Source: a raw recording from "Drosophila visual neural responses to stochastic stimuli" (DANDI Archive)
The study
The authors image neurons of the motion-detection circuit in the optic lobe of living fruit flies during visual stimulation, and alter ion channel expression in single cell types to ask how the timing of inputs to the direction-selective T4 and T5 cells relates to the speed tuning of motion detection. Mi1 is one of the excitatory inputs to T4, which responds to moving light edges.

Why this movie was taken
It is one of many recordings, collected to measure responses of Mi1 in control flies and in flies with altered channels. This is a female control fly (Mi1_GC6f) with no manipulation listed. Mi1 neurons carry the calcium sensor GCaMP6f (brighter when calcium rises), imaged by two-photon microscopy at 930 nm. One grey fluorescence panel; no structure is labelled. The clip is an excerpt (raw frames 1069-1848 of 11368), 0 to 59.69 s, 195 frames, each the average of 4 raw frames (about 0.31 s, assuming the stated 13 Hz; the series header says 3 Hz, taken to be an error), so faster changes are blurred. Stored frames appear already motion-corrected, which can leave black margins and jumps. Smoothed by 1 px, fixed contrast, enlarged 2x; bleaching not corrected. Orientation may be rotated or mirrored. Scale not recorded. The stimulus shown during this clip is not stored; horizontal stripes or uniform flicker are probably stray stimulus light. The excerpt was not chosen for its content and may be uneventful.

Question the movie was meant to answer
How does calcium in Mi1 neurons of a control fly vary over time during a visual stimulation session, and where in the field?

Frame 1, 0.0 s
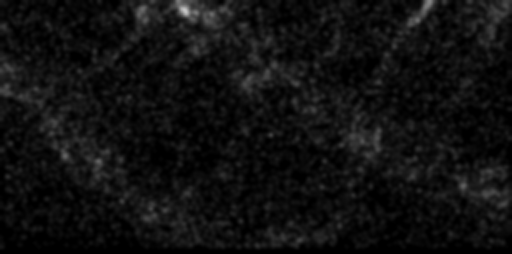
Mi1 neurons, imaged here in a living fly's optic lobe, repeat once per visual column in the medulla, so neighbouring cells sample neighbouring points in space. In other work, their main input L1 releases glutamate, and Mi1 inverts that signal to respond to brightening. Glutamate-gated chloride channels and GABA receptors across the circuit both contribute, and Mi1 still responds when it alone lacks the glutamate-gated channel (PMC6845231). Brightening reduces L1's release, so Mi1 depolarizes, calcium enters, and its terminals in the deep medulla release acetylcholine onto T4 dendrites. T4 compares Mi1 with inputs of different timing and sign to extract the direction of moving light edges. That is why Mi1's kinetics matter, and this unmanipulated fly supplies the baseline. GCaMP6f should report each cell's calcium, although averaging over 0.3 s blurs its fast onset.

At the start, Mi1 calcium appears low: GCaMP6f is barely above noise along two patchy bands separated by a darker zone. These are probably two layers of Mi1 arbors, with the patches perhaps belonging to single columns; the close-up shows a few such clumps at the end of one band. A thin process and a brighter curved rim lie outside the bands. The process is probably an Mi1 axon, since another control fly shows similar processes bridging and leaving its two arbor bands; the rim is unidentified. One frame cannot separate resting calcium from differences in sensor expression or focal depth, so only change over time will reveal activity.

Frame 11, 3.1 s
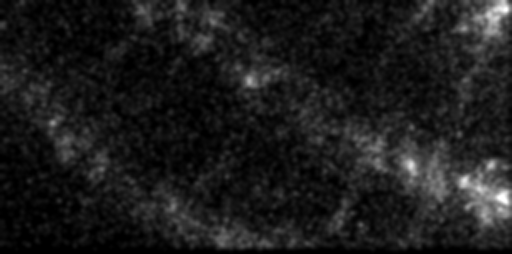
A group of neighbouring Mi1 cells now raises its calcium, probably because their columns have just seen a brightening. For the first 2.5 s Mi1 stayed near baseline; by 3.1 s GCaMP6f has risen several-fold in clumps at one end of the upper band, while the rest of that band changes little. This suggests local drive rather than uniform excitation, though the stimulus is unknown.

A patch beyond the band, on the side away from the lower band, brightens too, and faint processes appear to lead from it toward the active end and onward toward the lower band, part of which brightens weakly. In other work, each Mi1 axon crosses the medulla with arbors near M1, M5 and M9–10, so the same cells may be active at three depths, not just the two layers first proposed.

The curved rim and thin process fade and return out of step with this, probably from slight tissue movement. Movement could contribute here, but the clumps brighten in place, favouring calcium.

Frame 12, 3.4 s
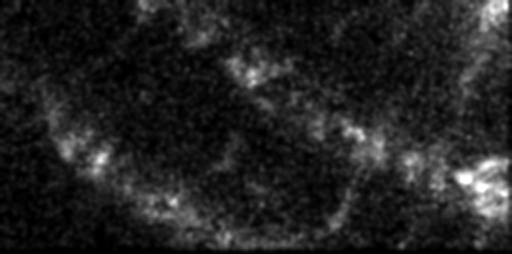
Mi1 calcium now probably rises in more columns while the group at the end of the upper band nears its peak. GCaMP6f in that group climbs by about a third, as expected if drive from the same columns continues and the sensor, which lags calcium, is still accumulating signal. A clump farther along the upper band nearly doubles, and the stretch of the lower band farthest from the end group roughly doubles as well, while the two clumps beside the group level off. This suggests that drive is reaching other columns rather than growing only where it began, though the stimulus is unknown.

The group's spots look rearranged but keep much of their earlier pattern, so unequal calcium among its arbors may explain the change as well as a shift in depth. A thin process curving between the two bands sharpens in the same step, along with the streak below the outer patch. Both are probably Mi1 axons, which would brighten with the calcium of their own cells, so their appearance is not good evidence of refocusing. A small tissue shift may still add to it.

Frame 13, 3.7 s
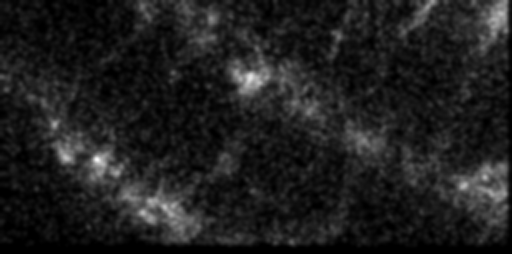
Mi1 activity probably shifts from the end of the upper band to other columns within one 0.3 s step. The end group loses about half its signal and the two clumps beside it more than half, while a clump in the middle of the upper band brightens by about 40% and the lower band's stretch farthest from the end group gains somewhat more. In the end group, pumps and exchangers would be clearing calcium as drive stopped. In other neurons, GCaMP6f falls by half in a few tenths of a second, so this drop is fast but possible.

Opposite changes in the same step argue against a general loss of focus, although a tilt could favour one side. The group's remaining spots still overlap those at 3.4 s, which favours calcium falling in place. The process curving between the bands fades with the end group as an oblique process beyond the middle of the upper band appears, as axons of different Mi1 cells would if their columns were driven at different times. The end group leading the middle clump and lower band could reflect a stimulus crossing visual space, but the stimulus is unknown.

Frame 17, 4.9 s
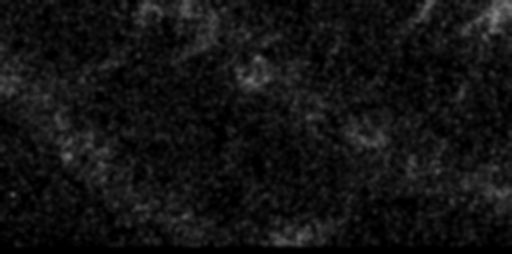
Mi1 calcium probably falls back toward baseline in both bands, with columns peaking and recovering at different times. The end group keeps fading from 3.7 s. The middle clump is already declining at 4.0 s, when the next clump toward the end group peaks. In the lower band's stretch farthest from the end group, the broad patch dims from 4.0 s while two neighbouring clumps stay bright until 4.3 s. Those clumps lose much of their signal by 4.6 s and are almost gone by 4.9 s, a pace GCaMP6f could follow as drive stops and pumps clear calcium. Staggered drive across visual columns would produce this order.

Tissue tilting through focus is a weaker explanation, because the clumps dim near their original places. The outer processes beyond the middle of the upper band are brightest at 4.0–4.3 s, about 0.7 s after the streak near the end group, which matches later responses in the cells whose axons they probably are. Some movement is still likely, since outlines change. A small patch between the bands, on a process rising from the lower one, brightens and fades with the lower stretch; it may be a middle arbor, perhaps in M5, or the axon itself.

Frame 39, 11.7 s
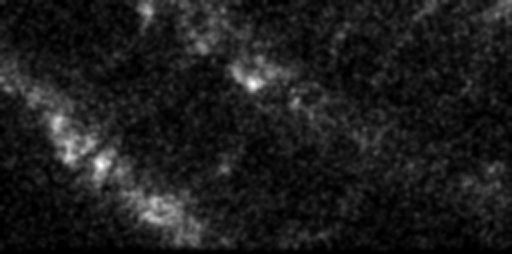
Mi1 cells in a run of neighbouring columns probably raise their calcium together after about 6 s near baseline. Both bands stay dim through 10.5 s; by 11.7 s GCaMP6f has risen four- to sixfold along the stretch of the lower band farthest from the end group, in clumps the size of single-column arbors. Brightening in their columns could cause this by relieving L1's inhibition, but the stimulus is unknown, and spontaneous drive is possible.

Movement explains this rise poorly. At 9.5 s the same clumps sit in nearly the same places with a similar upper-band pattern, only much dimmer, and the end group stays at rest while the lower stretch climbs. A change in depth may still add to it.

In the upper band, the middle clump also brightens to about twice its resting level, having begun a small rise by 9.5 s. A small spot on the process between the bands brightens too. This fits the same cells being active at several depths, as at 3.7–4.0 s, though no single cell can be traced between them.

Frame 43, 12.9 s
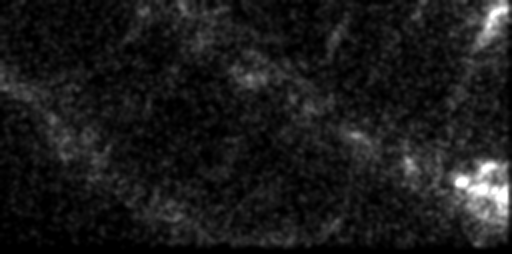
Mi1 activity probably passes along the upper band, from column to neighbouring column. The middle clump peaks near 12.0 s, the next clump and one farther along brighten by 12.3 s, and the end group starts rising at 12.6 s and is brightest at 12.9 s, about seven times its resting level. Meanwhile the lower band's active stretch peaks near 12.0 s and is close to baseline by 12.9 s, as expected if drive stops and pumps clear calcium. This broadly reverses the order near 3 s, when the end group led and the middle clump and lower stretch followed by about half a second. Because columns map visual space, an edge or bar crossing the field first one way and then the other could produce both orders, as could internally driven activity; the stimulus is unknown.

The end group and the outer patch rise strongly together, as they did near 3 s, with a faint process between them. The group's spots return in nearly the arrangement they had at 3.4 s, so a real calcium response is likely in both episodes, perhaps in the same cells at two depths. A slight tilt through focus could still exaggerate the handover.

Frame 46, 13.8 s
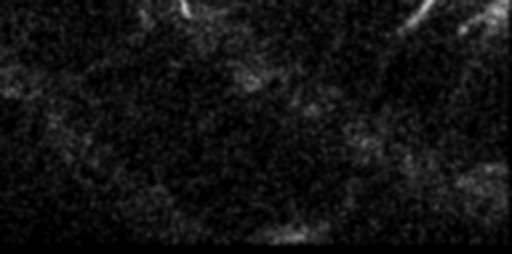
Mi1 cells at the end of the upper band probably clear their calcium as drive to their columns stops. The end group is still bright at 13.2 s, falls sharply by 13.5 s and is near baseline by 13.8 s. Its faint remaining spots then lie almost where the bright ones were at 12.9 s, which favours calcium falling in place over loss of focus, as does GCaMP6f's known decay. Movement has not stopped, since the curved rim and another outer process sharpen meanwhile. The outer patch fades more slowly.

The two clumps just before the end group begin to brighten with it but peak at 13.2 s, one step later, then fade too, and the process reaching them from the outer patch peaks with them, as an axon of those cells would. Activity therefore does not pass strictly from column to column, although the end of the upper band still follows the middle by about a second.

A patch of the lower band at the edge of the imaged area, where the curving process arrives, brightens steadily from 13.2 to 13.8 s. It may be a later response in other columns, or arbors shifting into view.

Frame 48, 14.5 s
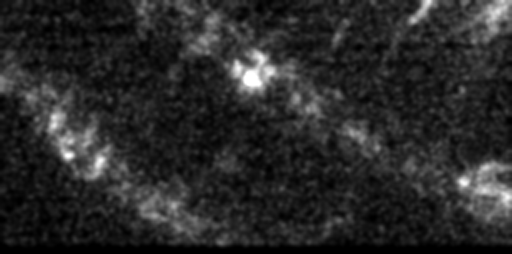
Mi1 cells in the middle of the upper band respond first as stimulus light probably comes on at about 14.2 s. The background rises everywhere, even in empty areas, and fine horizontal stripes appear; this added signal is light, not calcium. Above it, GCaMP6f in the middle clump's core triples by 14.2 s, in the same 0.3 s step. In the lower band's stretch farthest from the end group it has begun to rise, and both climb further by 14.5 s. Light onset would reduce L1's release and let Mi1 depolarize, so this is the best candidate so far for a visual ON response. The rises near 3 and 12 s had no such light step, so their drive remains unknown.

The clump's core and surrounding lobes brighten nearly in place, as expected if calcium enters the branches of one or a few columnar arbors. The return of the 11.7 s pairing strengthens the case that the same cells are active at two depths.

This time the end group brightens within the same 0.3 s step as the lower stretch, not about a second later, as expected if light reaches many columns at once. The lower band's edge patch fades by 14.5 s, so its brightening was brief.

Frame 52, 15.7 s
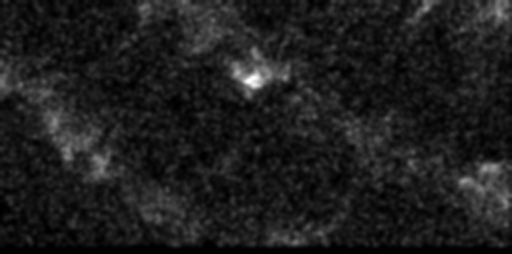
Mi1 cells with arbors in the lower band's stretch farthest from the end group probably clear much of their calcium while the light stays on. GCaMP6f there peaks at 14.8 s, drops sharply by 15.1 s, then fades more slowly to about twice its resting level by 15.7 s. The raised background does not fall with it, so the decline is probably not a response to the light going off. In other flies, Mi1 answers light onset with a calcium peak that relaxes to a sustained plateau (PMC13211874), and inhibitory feedback helps limit the peak. Here the clumps stay in nearly the same places, which favours calcium removal over loss of focus, although a shift in depth may have exaggerated the drop when much of the field softened together at 15.1–15.4 s.

The middle clump of the upper band falls to about two-thirds of its peak and then holds, with its core still bright at 15.7 s, and the end group also stays above its earlier resting level. If the middle clump and lower stretch belong to the same cells, calcium is sustained more at one depth than the other; otherwise, different columns are involved.

The lower band's edge patch brightens slightly from 15.1 s as its neighbours fade, as it did near 13.5 s, perhaps a delayed response in other columns or recurring movement.

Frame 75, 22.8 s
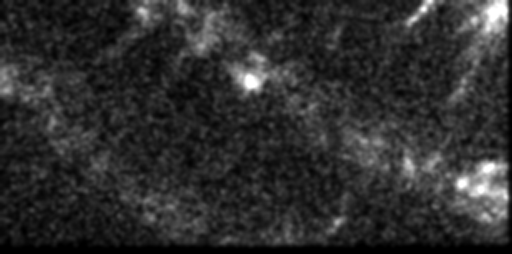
Mi1 calcium probably reaches a low across both bands by 18.2 s, then rises again mainly in the upper one. The lower band and the clumps beside the end group are then back near the level seen before the light, but the end group stays above it. The middle clump leads the new rise: it recovers from 18.5 s, its core is bright by 20.3 s, and it is still bright at 22.8 s. The end group climbs gradually, with one spot standing out at 20.3 s, and is brightest at 22.8 s, when the two clumps beside it also rise. This build-up over seconds is slower than GCaMP6f needs, suggesting sustained or repeated drive, or slow drift in depth. The background stays raised, so the light is probably still on, but the pattern shown is unknown.

The lower band's stretch farthest from the end group stays weak throughout, so the middle clump can be active without it. That weakens the suggestion that the pair are the same cells at two depths, unless focus has left the lower arbors.

The outer patch and the processes leading from it again rise with the end group and its neighbours, as the axons of those cells would. Movement may add to both.

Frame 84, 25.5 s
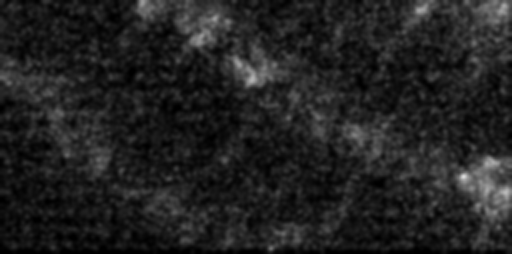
Mi1 calcium probably stays raised in the upper band for about another second, then declines gradually. At 23.1 s it also rises for a single 0.3 s step across most columns: the middle clump reaches its highest level of this interval, and the lower band's stretch farthest from the end group nearly doubles before falling back. Brief shared drive, or a moment of better focus, could do this. The middle clump's core remains bright through 24.0 s, weakens by 24.6 s and is a diffuse remnant by 25.5 s. The end group follows a similar course but is still well above its resting level at 25.5 s. GCaMP6f would decay much faster if calcium entry simply stopped, as it may have near 13.5 s, so drive to these columns is more likely tapering or repeating. The group's main spots keep roughly the same arrangement through 25.2 s, supporting calcium falling in place.

The outer patch and processes fade over the same period. As probable Mi1 axons they should dim with their arbors, but a depth shift could also produce some of the decline. The process curving between the bands is clearest at 23.7 s and fades with the columns it leads to. The clump beyond the middle one, away from the end group, holds its signal at 25.5 s, so the dimming is not uniform.

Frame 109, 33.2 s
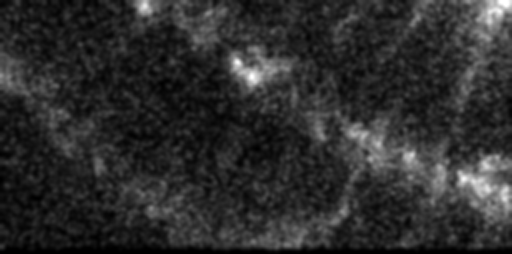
Mi1 cells in the middle of the upper band are probably driven again, and activity then spreads or shifts toward the end group. The middle clump's core is bright at 26.8 s, dips at 28.0 s and peaks near 30.8 s, so the fall I described at 25.5 s was a pause rather than the end of drive. The lower band brightens along much of its length by 29.5 s, most strongly at 30.8 s in the stretch farthest from the end group, then declines. This joint rise fits activity at two depths, but at 26.8 s the middle clump was bright while the lower band stayed weak, so the pairing is still unproven.

The end group strengthens at 32.0 s, and the columns between it and the middle clump follow, brightest at 33.2 s. Later drive to neighbouring columns could explain this order. The process curving between the bands and an outer process build up with these columns, as the axons of the same cells would, and the group's spots keep much of their earlier arrangement even where they merge. A change in focal depth may add to this late rise but is not needed to explain it.

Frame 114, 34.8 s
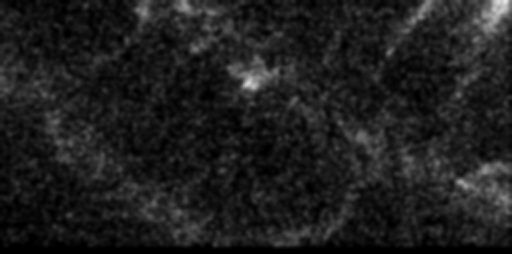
Mi1 calcium probably falls in the end group and the columns leading to it as the late drive described at 33.2 s ends. These columns dim slightly by 33.8 s, rebound at 34.2 s, then drop sharply. By 34.8 s the in-between columns and the end group have lost about half or more of their signal but remain above the level seen before the light came on. The end group's innermost spot outlasts its neighbours at 34.5 s and then falls by a third. It stays nearly in place, which favours calcium clearing there, perhaps in one arbor driven slightly longer.

The 34.2 s rebound spans the field for a single step: the end group rises by nearly a third, while the lower band's stretch farthest from it more than doubles. A brief drive shared by many columns could produce this, and so could tissue passing through better focus; at 0.3 s per step the two cannot be told apart.

The middle clump dims too, but its core remains the brightest spot in either band at 34.8 s, so its columns may still be driven or clear calcium more slowly. One outer process is still sharp then, so the late fading is not uniform loss of signal, although a tilt could contribute.

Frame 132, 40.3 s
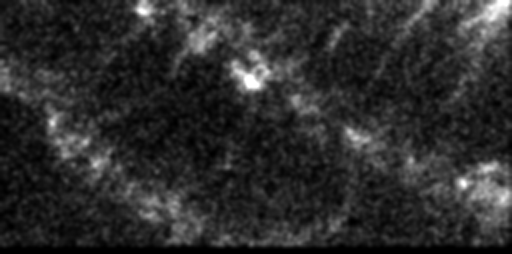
Mi1 cells across both bands probably raise calcium almost together at the end of this interval, after a few seconds of weaker activity. From about 36.3 to 37.5 s the end group and the stretch of the lower band farthest from it brighten modestly, then fade by 39.4–40.0 s. The middle clump's core recovers from 39.7 s, and by 40.3 s GCaMP6f there and in the end group is more than twice its level at 39.4 s; the lower band doubles or triples and the columns between rise too. Widespread brightening could relieve L1's inhibition in many columns at once, but the pattern shown is unknown.

Better focus may add to this rise, since the curved rim and outer processes sharpen in the same step, although the processes are probably Mi1 axons that should brighten with their arbors. It is probably not the whole cause: at 34.8 s the rim and one process were similarly clear, yet the bands were dim. The zone between the bands brightens little, so stray light cannot explain the rise.

The middle clump never fades fully. Its core was two to three times brighter than its neighbours even before the first rise, so part of this persistent glow probably reflects more sensor or higher resting calcium. Its floor has been higher since the light came on, so sustained drive may contribute.

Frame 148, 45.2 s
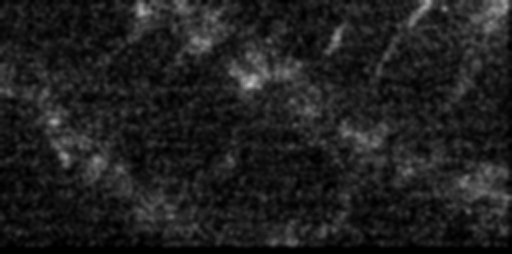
Mi1 cells across both bands probably raise calcium together again about 3–4 s after the 40.3 s rise, in two closely spaced peaks, then lose much of it within a second. The earlier rise decays unevenly: the lower band is weak by 42.8 s, while the middle clump's core and the end group stay moderately bright. At 43.1 s the end group and the columns leading to it jump first, and after a brief dip GCaMP6f rises in all of them at 44.0–44.3 s, most sharply in a few spots of the lower band's stretch farthest from the end group. Repeated drive to many columns would fit, but the pattern shown is unknown.

The rim and outer processes brighten with the peak too. For the processes, probable Mi1 axons, this may be calcium in the same cells; for the rim, which follows tissue movement elsewhere, some refocusing is likely. By 45.2 s both bands have fallen while two outer processes remain sharp, favouring calcium clearance for much of the drop. The end group's innermost spot blurs at 41.2 s, then returns in place, so that brief loss was probably movement. The middle clump's core falls well below its 44.0–44.3 s level, so resting signal explains only part of its glow.

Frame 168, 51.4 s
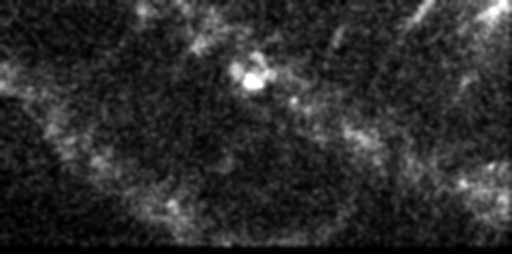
Mi1 cells across both bands probably clear most of their calcium by 49.2 s, then are driven again, most strongly in the middle clump. The end group stays moderately bright until 47.4 s and fades later than the lower band. The middle clump's core shrinks to a faint remnant but never disappears. Its remnant matches its level before the first rise, and the end group also returns nearly to that level while the raised background shows the light is still on. This is probably resting signal, so drive to these columns can lapse during the light. By 50.5 s GCaMP6f has recovered in the core, and by 51.4 s the core and its lobes are the brightest seen in this interval. The columns leading to the end group rise too, as do the end group itself and the lower band along most of its length. Broad drive that is strongest in a few columns would produce this, but the pattern shown is unknown.

Better focus may contribute, since the outer processes strengthen and the clump's lobes become distinct. But the outer patch is already near its brightest at 50.5 s, while the core climbs by about a third afterward in nearly the same place, favouring calcium entry for that last rise.

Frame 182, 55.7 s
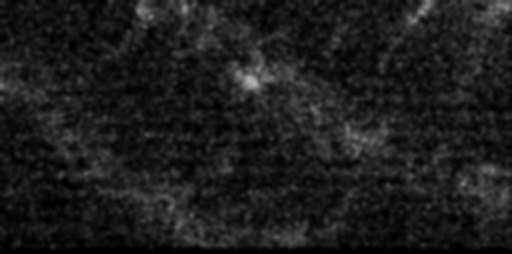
Mi1 calcium probably keeps rising across both bands for about another second, peaks near 52.3–52.6 s, and then declines at different rates. At the peak the middle clump, the columns leading to the end group and the lower band's stretch farthest from it are all bright, the broadest activity of this interval. The middle clump's lobes fall first, clearly weaker by 52.9 s, while its core stays bright through 55.4 s. Longer calcium entry there, or the higher resting signal suggested earlier, could explain this. A brief second rise at 53.5 s is confined to the far tip of the lower stretch and the upper-band clump beyond the middle one, so these columns may be driven slightly later. By 54.2 s that stretch has fallen by about half or more while the outer processes remain sharp, favouring calcium clearance over general loss of focus.

The final drop is less certain. By 55.7 s the core and end group are about 40% weaker than one step before, and the outer processes have dimmed too. A rapid calcium fall in both would look the same as a shift in depth. The faint horizontal stripes are the stray light present since 14.2 s; it adds background and does not mark a new stimulus change.

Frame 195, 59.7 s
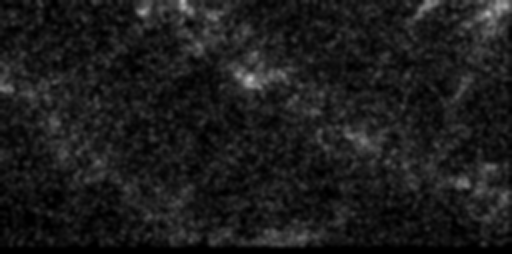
Mi1 cells across both bands probably raise calcium briefly once more, then settle to a lower level. By 56.0 s the end group, the middle clump and the columns between them have rebounded, and the lower band's stretch farthest from the end group follows at 56.3 s. So quick a recovery in place suggests that the 55.7 s dip was at least partly a depth shift. By 57.8 s the in-between columns have faded, while the middle core and a few lower-band spots stay bright, perhaps from longer drive there.

By 58.5 s both bands are close to the levels they had before the first rise, and they stay low for about a second, so this looks more like calcium returning to rest than a passing defocus. At 59.1 s an outer process is sharp again, yet both bands stay dim, which agrees. The background has not fallen, so the light is probably still on. The middle core and the end group's innermost spot recover modestly by 59.7 s, without the lower band.

Over the minute, Mi1 calcium rises recurrently, most persistently in the middle clump. Only the rise at 14.2 s coincides with a visible step in stimulus light; no other rise can be tied to the unrecorded stimulus.

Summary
Mi1 neurons repeat once per visual column. In other work, brightening reduces L1's glutamate release, so Mi1 depolarizes, calcium enters and its terminals excite T4. Here GCaMP6f appears to show recurrent calcium rises in two bands, probably Mi1 arbor layers, joined and left by thin processes that are probably Mi1 axons. Both bands began dim. Two early episodes ran in roughly opposite orders: near 3–4 s the upper band's end group led the middle clump and the lower stretch farthest from the end group; near 12–13 s those two led the end group by about a second. At 14.2 s the background rose and stayed raised, with stripes, so stimulus light probably came on. The middle clump tripled by then, and the lower stretch and end group followed within 0.3–0.6 s. The lower stretch then faded, while the middle clump and end group stayed raised. From 19 to 25 s activity was mainly in the upper band. Broader rises came near 30–33, 40.3, 43–44.3, 52.3–52.6 and 56 s. Both bands were near their pre-light levels at 49 and 58.5–59.4 s.

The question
The movie answers this partly. Before the light, Mi1 calcium rose in brief, sequential episodes of one to two seconds that lifted columns two- to eightfold. Afterward it varied as irregular rises lasting from under a second to several seconds, mainly in the upper band. The end group and middle clump, almost uncorrelated before 14.2 s, then rose and fell largely together. The middle clump is active most often but also has the highest resting signal. The zone between the bands stays mostly dark above stray light. Clumps that brighten in place, and patterns that return in different episodes, support calcium. Tissue shifts recur about every two seconds but have little consistent effect on arbor brightness; slower depth drift cannot be excluded, and brief field-wide changes (34.2, 55.7 s) remain ambiguous. Stimulus tuning cannot be determined; a response latency can only be bounded, to about 0.3 s for the middle clump at the light step.

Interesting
1. Activity crosses the columns in opposite orders near 3 and 12 s, before any visible stimulus light. A dim moving pattern could cause this, or internally driven activity. The order is fairly certain, its cause is not; repeat in darkness and with bars moving in known directions, imaging faster.

2. After light onset the lower stretch returns nearly to rest within about 3 s while the end group, and to a lesser extent the middle clump, stay raised, and at 22.8 s the middle clump is bright without the lower band. In other flies Mi1 shows an ON peak followed by a plateau (PMC13211874). Calcium could be sustained differently across Mi1 layers, or these arbors could belong to different columns. In another control fly the two bands vary together. Confidence is low; label single Mi1 cells sparsely and image both depths together.

3. The middle clump's core outlasts its lobes and neighbours (15.7, 52.9–55.4 s), and it was two to three times brighter than its neighbours before any activity. More sensor or higher resting calcium explains part of this; longer drive or slower clearance may add. Compare decay after identical flashes across columns, using a calcium-insensitive marker in the same cells.

